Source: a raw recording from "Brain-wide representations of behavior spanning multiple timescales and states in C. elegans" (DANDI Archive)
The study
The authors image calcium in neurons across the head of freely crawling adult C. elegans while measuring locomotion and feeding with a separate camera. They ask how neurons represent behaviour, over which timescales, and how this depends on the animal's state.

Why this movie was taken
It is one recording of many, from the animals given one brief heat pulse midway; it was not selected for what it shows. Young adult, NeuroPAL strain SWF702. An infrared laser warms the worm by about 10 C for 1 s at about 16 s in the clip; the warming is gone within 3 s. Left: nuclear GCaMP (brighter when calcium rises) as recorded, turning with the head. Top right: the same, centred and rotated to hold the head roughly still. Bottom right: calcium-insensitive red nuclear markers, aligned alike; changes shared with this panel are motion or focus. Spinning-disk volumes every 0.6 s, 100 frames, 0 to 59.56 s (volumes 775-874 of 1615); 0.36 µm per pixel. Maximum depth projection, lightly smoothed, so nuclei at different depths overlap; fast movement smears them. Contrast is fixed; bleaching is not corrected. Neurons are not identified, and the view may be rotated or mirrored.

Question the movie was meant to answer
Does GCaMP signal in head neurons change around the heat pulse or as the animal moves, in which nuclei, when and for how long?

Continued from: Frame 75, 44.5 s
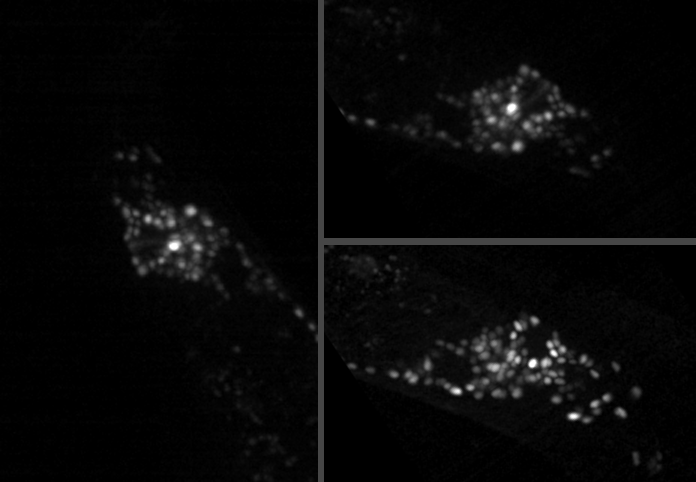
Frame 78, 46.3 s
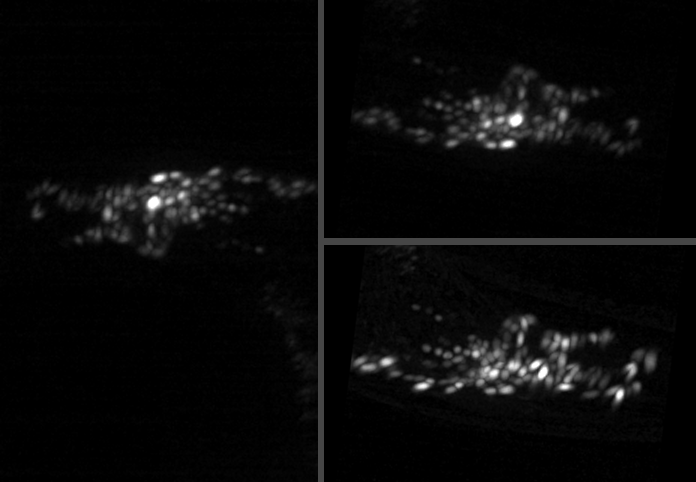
The worm finishes its long reversal and turns forward, about 29-30 s after the pulse, while bending dorsally; backing is recorded until about 45.7 s. The ganglia and anterior cord turn only modestly at first, then swing quickly by 46.3 s, by about an eighth of a turn in all. The faint, gut-like tissue behind keeps roughly its heading, so a dorsal bend deepens behind the ganglia while the nose merely comes into line. A bend that reaches the nose last suits a reversal wave moving forward just before the switch. Crosswise smear of nose-ward nuclei in both markers fits this sideways sweep.

The ventral-edge nucleus is now second only to the deep signal. It becomes about 70% brighter between 44.5 and 45.1 s, but its red markers rise by the same proportion, so this step comes from position or focus. Its GCaMP/red ratio, however, is well above that seen in the earlier forward run, so it has probably been active during the reversal. The deep spot becomes two-lobed at 45.1 s and compact again by 46.3 s, and is at its strongest here, at the end of backing. The compact form at 44.5 s therefore more likely reflected overlap than calcium loss.

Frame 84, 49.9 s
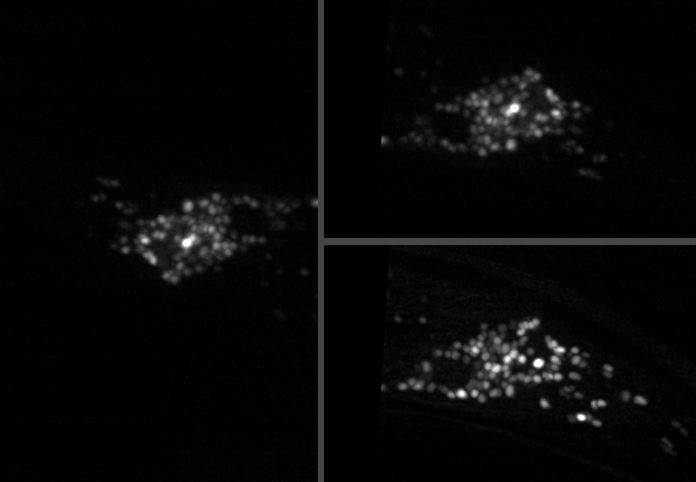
The worm makes a short forward move after its long reversal, slows, and starts backing again at about 49.9 s, 33-34 s after the pulse. Recorded speed averages about 0.06 mm/s forward up to 48 s and then falls to about zero. Head posture barely changes from 46.9 to 48.7 s, so the head is carried nearly straight, without the swings of the earlier runs, or the worm is already pausing for part of this time. By 49.3 s the cord and rear ganglia sweep sideways while the nose is steadier, and by 49.9 s the nose flexes ventrally as the new reversal begins. The ganglia become shorter and broader in both markers, so bending or rolling has rearranged them.

Neurons of the reversal lose calcium in this gap. The ventral-edge neuron's GCaMP/red ratio falls by about a quarter from 46.3 to 48.7 s, through still, sharp volumes, and the deep paired signal drops by about a fifth but stays brightest. The rear dorsal-looking nucleus recovers only weakly, to about half its level in earlier runs, consistent with a brief and slow forward bout. A nose-ward nucleus stands out from about 48.1 s and may be active.

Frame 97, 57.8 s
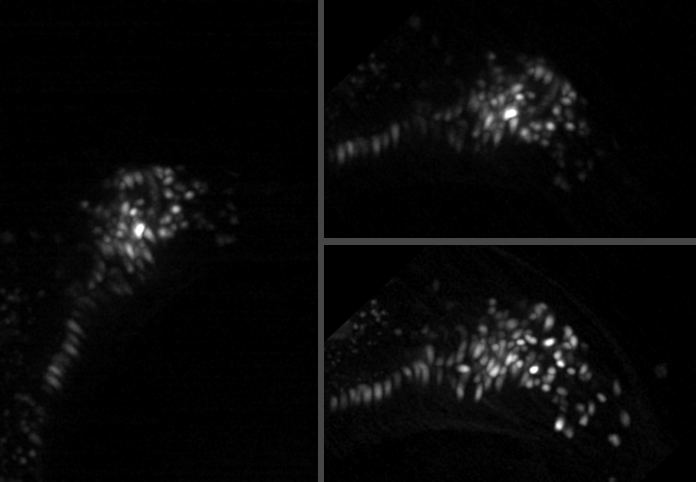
The worm is backing again, 34-42 s after the pulse (recorded mean about 0.05 mm/s backward, slowing), and is re-oriented strongly as it does so. By 52.3 s the ganglia tilt dorsally behind a ventrally flexed nose, and at 54-56 s the cord and ganglia lie along one dorsal-looking curve. The head then sweeps ventrally through nearly half a turn by 57.8 s. Drawing the body backward along a dorsal curve turns the head ventrally, so backing explains most of the sweep. Only from about 56.6 s does a ventral bend appear at the nose and spread into the ganglia, which may prepare the turn that often ends a reversal. In other work, RIV and SMDV drive such turns; neither is identified here.

Reversal-linked signals build up again. The deep paired spot regains about a quarter of its GCaMP and stays brightest. A ventral-edge nucleus gains from 51.7 to 55.9 s, its GCaMP/red ratio rising by about half, with a deeper neighbour bright beside it. Its dimming at 56.6-57.8 s is largely shared with the red markers, so it is not good evidence of a calcium fall. The rear nucleus of the forward runs stays dark. Narrowed, crosswise cord nuclei in both markers reflect compression or movement.

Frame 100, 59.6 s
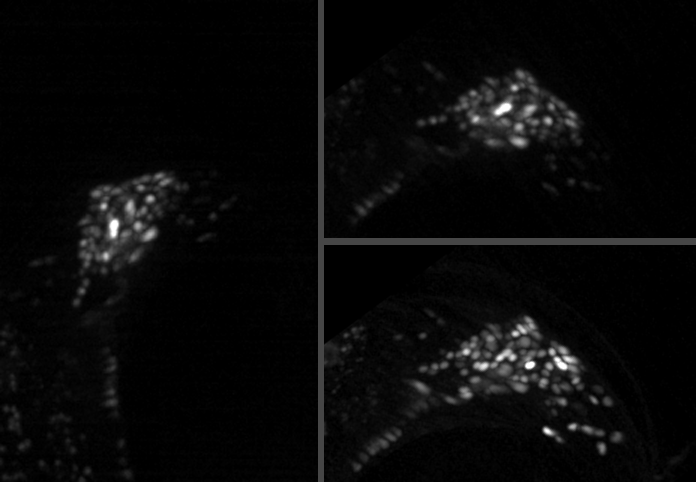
The worm is at the end of its third reversal, almost stationary (recorded mean about 0.01 mm/s backward), and its ventral bend deepens to the end of the recording, about 42-44 s after the pulse. The nose keeps nearly the same heading, while the anterior cord swings by roughly a tenth of a turn and now meets the head at about a right angle or more. A head that turns little as the neck bends deeply suits slow backing or pivoting into a ventral turn; forward crawling is not recorded. The ganglia shorten and a dim gap opens in front of the cord in both markers, so this is bending and rolling rather than silenced neurons.

The deep paired signal reaches its highest GCaMP near 58.4-59.0 s and stays brightest. It was strong at the start of the clip and has risen in every reversal since the heat, including two begun long after the warming, so it reports the reversal state better than heat. The ventral-edge nucleus keeps a steady GCaMP/red ratio, so its brightness at 59.6 s is not new activity. Overall, heat is followed by repeated reversing and by feeding that does not return, with no brain-wide calcium surge.

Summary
The worm's head ganglia sense its surroundings and command crawling, reversing and feeding; nuclear GCaMP reports each neuron's calcium with a lag. Before the heat, the worm crawled forward at about 0.04-0.05 mm/s, fed steadily, and swung its head dorsally and ventrally in cycles of roughly 8 s. Within about a second of the pulse its head lurched (16.8 s) and it backed until 25.9 s. It then ran forward (25.9-33.7 s), backed again (33.7-45.7 s), moved forward briefly, and backed a third time from 49.9 s to the end, with a deep ventral bend in the last seconds. Direction comes from the recorded velocity; head posture alone was a poor guide. Pumping fell from about 2 per second to almost none after the pulse and did not return. Calcium followed these states: a rear dorsal-looking nucleus was bright in the longer forward runs and dark in reversals, whereas a deep signal, probably two nuclei, faded in runs and climbed in each reversal.

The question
Yes, in a few nuclei. The rear dorsal-looking nucleus is bright from about 2.4 to 16.2 s, dark from 17.4 s, bright again at about 29-33 s, and fades as the second reversal starts; its rise in the short forward move at 46-49 s is weak. The deep signal loses nearly half its GCaMP by 14-15 s, rises to a peak at 26-28 s, falls to 35.5 s, peaks again at 43-46 s, dips near 50 s and rises to the end. A ventral-edge nucleus gains GCaMP relative to red at 19-22 s and 52-56 s and loses it at 46-49 s. Cord nuclei stand out at 9.0-9.6 s and 24.1-28.9 s. At the pulse itself GCaMP does not surge but drops across the ganglia, to about 60% of baseline relative to red, and recovers within about 3 s. Other heated worms dip too and an unheated one does not, so this is probably heat acting on the sensor, and it may hide early sensory responses. The brightest pixels are saturated, so peaks of the deep signal are underestimated.

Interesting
1. The deep signal and the rear nucleus trade places with direction. The deep one starts late, peaks near the end of backing and decays slowly, as reported for AVA (PMC8439659); the rear one would fit a forward-state neuron. In another heated worm a bright nucleus also darkens within about a second of the pulse while a deep spot brightens. Confidence is moderate that both report locomotor state, low on identity. NeuroPAL identification and per-nucleus GCaMP/red traces aligned to many reversals would test this.

2. Feeding stops for the rest of the clip, through forward and backward movement alike, long after the warming. This suggests a lasting state change beyond the escape. Tyramine and octopamine signals from RIM and RIC suppress feeding in other work (PMC5860128) and could contribute. Confidence is moderate that heat caused it: an unheated worm kept pumping, but the other heated worms compared were hardly feeding beforehand. Heating and mock-pulsing many feeding worms, with and without tyramine, would test it.

3. No reversal longer than 1 s was recorded before the pulse, but three followed, two of them long after the warming. Heat may raise the tendency to reverse, or the later two may be spontaneous, since an unheated worm also reversed several times in a minute. Confidence is low. Comparing reversal rates after real and mock pulses would tell them apart.

